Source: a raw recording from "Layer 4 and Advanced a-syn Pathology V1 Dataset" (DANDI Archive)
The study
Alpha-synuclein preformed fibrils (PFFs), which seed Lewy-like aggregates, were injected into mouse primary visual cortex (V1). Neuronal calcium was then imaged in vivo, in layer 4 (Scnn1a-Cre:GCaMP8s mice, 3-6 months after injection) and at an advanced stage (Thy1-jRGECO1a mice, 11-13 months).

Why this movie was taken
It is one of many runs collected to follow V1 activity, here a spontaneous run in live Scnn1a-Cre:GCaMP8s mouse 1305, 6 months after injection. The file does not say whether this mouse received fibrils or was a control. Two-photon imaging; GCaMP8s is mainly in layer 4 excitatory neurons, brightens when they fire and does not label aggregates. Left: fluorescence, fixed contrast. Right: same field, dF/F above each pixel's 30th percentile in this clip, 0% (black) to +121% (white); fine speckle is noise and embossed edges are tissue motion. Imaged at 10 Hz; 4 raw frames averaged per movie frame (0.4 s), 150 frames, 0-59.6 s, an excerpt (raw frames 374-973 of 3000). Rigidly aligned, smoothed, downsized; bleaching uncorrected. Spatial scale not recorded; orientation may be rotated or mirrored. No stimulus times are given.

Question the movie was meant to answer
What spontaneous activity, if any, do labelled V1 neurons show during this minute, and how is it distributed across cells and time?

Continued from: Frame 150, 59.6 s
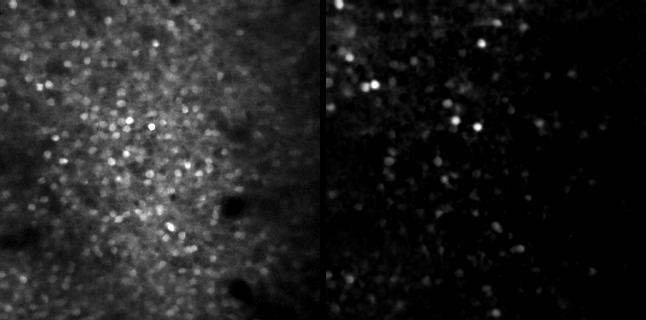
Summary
Layer 4 excitatory neurons of V1 receive thalamic and recurrent excitation, restrained by inhibition. GCaMP8s reports their recent firing, while neuropil signal pools activity in labelled dendrites and axons. Over the minute, brief shared pulses rose and fell over sparse bursts in individual neurons. Activity was scattered at 0.0 s, widened with the largest neuropil rise of the clip at 0.4 s and thinned by 2.4 s. A near-silent lull around 16.4 s gave way to a localised bout at 17.6 s and a broader rise at 20.0–23.6 s. From 24.8 to 34.8 s pulses recurred, some regional, some patch-wide (27.6 and 30.0 s). A deep, brief lull at 38.8 s ended as neurons restarted before strong neuropil drive, which rose in the middle and lower patch by 42.8 s and the upper field by 46.8 s. A lull of similar depth ran from 47.6 to 49.6 s, broken by a short pulse. One neuron burst intensely at 50.4 s, lighting processes that are probably its dendrites. Last pulses came from 53.2 to 58.4 s; by 59.6 s scattered neurons fired over neuropil that was nearly dark on the gap side. The leading neurons changed from episode to episode, with some overlap.

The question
Labelled V1 neurons are spontaneously active throughout, but sparsely: typically about eight, and rarely more than twenty, of some 250 resolvable somata rise more than 50% above baseline at once. Strong cells are scattered or loosely grouped, and the active set changes between 0.0, 17.6, 30.0, 42.8 and 59.6 s. Shared neuropil pulses, sometimes regional, recur irregularly, yet neurons also burst without them (40.8–42.4 s). The movie answers clearly that activity exists and is sparse and staggered. Quiet somata changed proportionally less than the surrounding neuropil during the pulses checked, so these are not mere brightness changes of the image. The movie answers only partly how synchronous firing is, because movement accompanies many pulses, dF/F clips at the top and hides anything below each pixel's 30th percentile, and 0.4 s frames blur spike timing. It says nothing about alpha-synuclein, since treatment is unknown.

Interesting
First, shared pulses seem to shift across the patch, from the lower, gap-side part to the upper field (26.4–27.2 s, 42.8–46.8 s). Across the whole minute the lower neuropil also tended to lead the upper by about one 0.4 s frame, in each third of the clip, though a second run from this mouse showed no such lead. Travelling cortical activity or arousal could cause this, the latter with body movement. Confidence is moderate in the lag, low in its cause. A calcium-insensitive reference channel, faster frames, and pupil and running records would test it.

Second, neighbouring neurons sometimes exchange dominance (27.2, 37.6, 58.0–59.6 s). Local inhibition or staggered shared input could cause this, but so could chance or focal shifts. Confidence is low. Comparing neighbours with distance-matched shuffles, using volumetric imaging, then silencing interneurons would test it.

Third, one neuron away from the gaps stayed near the ceiling from 18.4 to about 30.0 s, outlasting several pulses. It probably fired repeatedly, perhaps from unusual drive or excitability; I am moderately sure of the firing, not its cause. In other work, striatal PFFs raised spontaneous activity of layer 2/3 neurons in somatosensory cortex [PMC8643497], so targeted electrophysiology and comparing such cells in control and PFF mice would help.

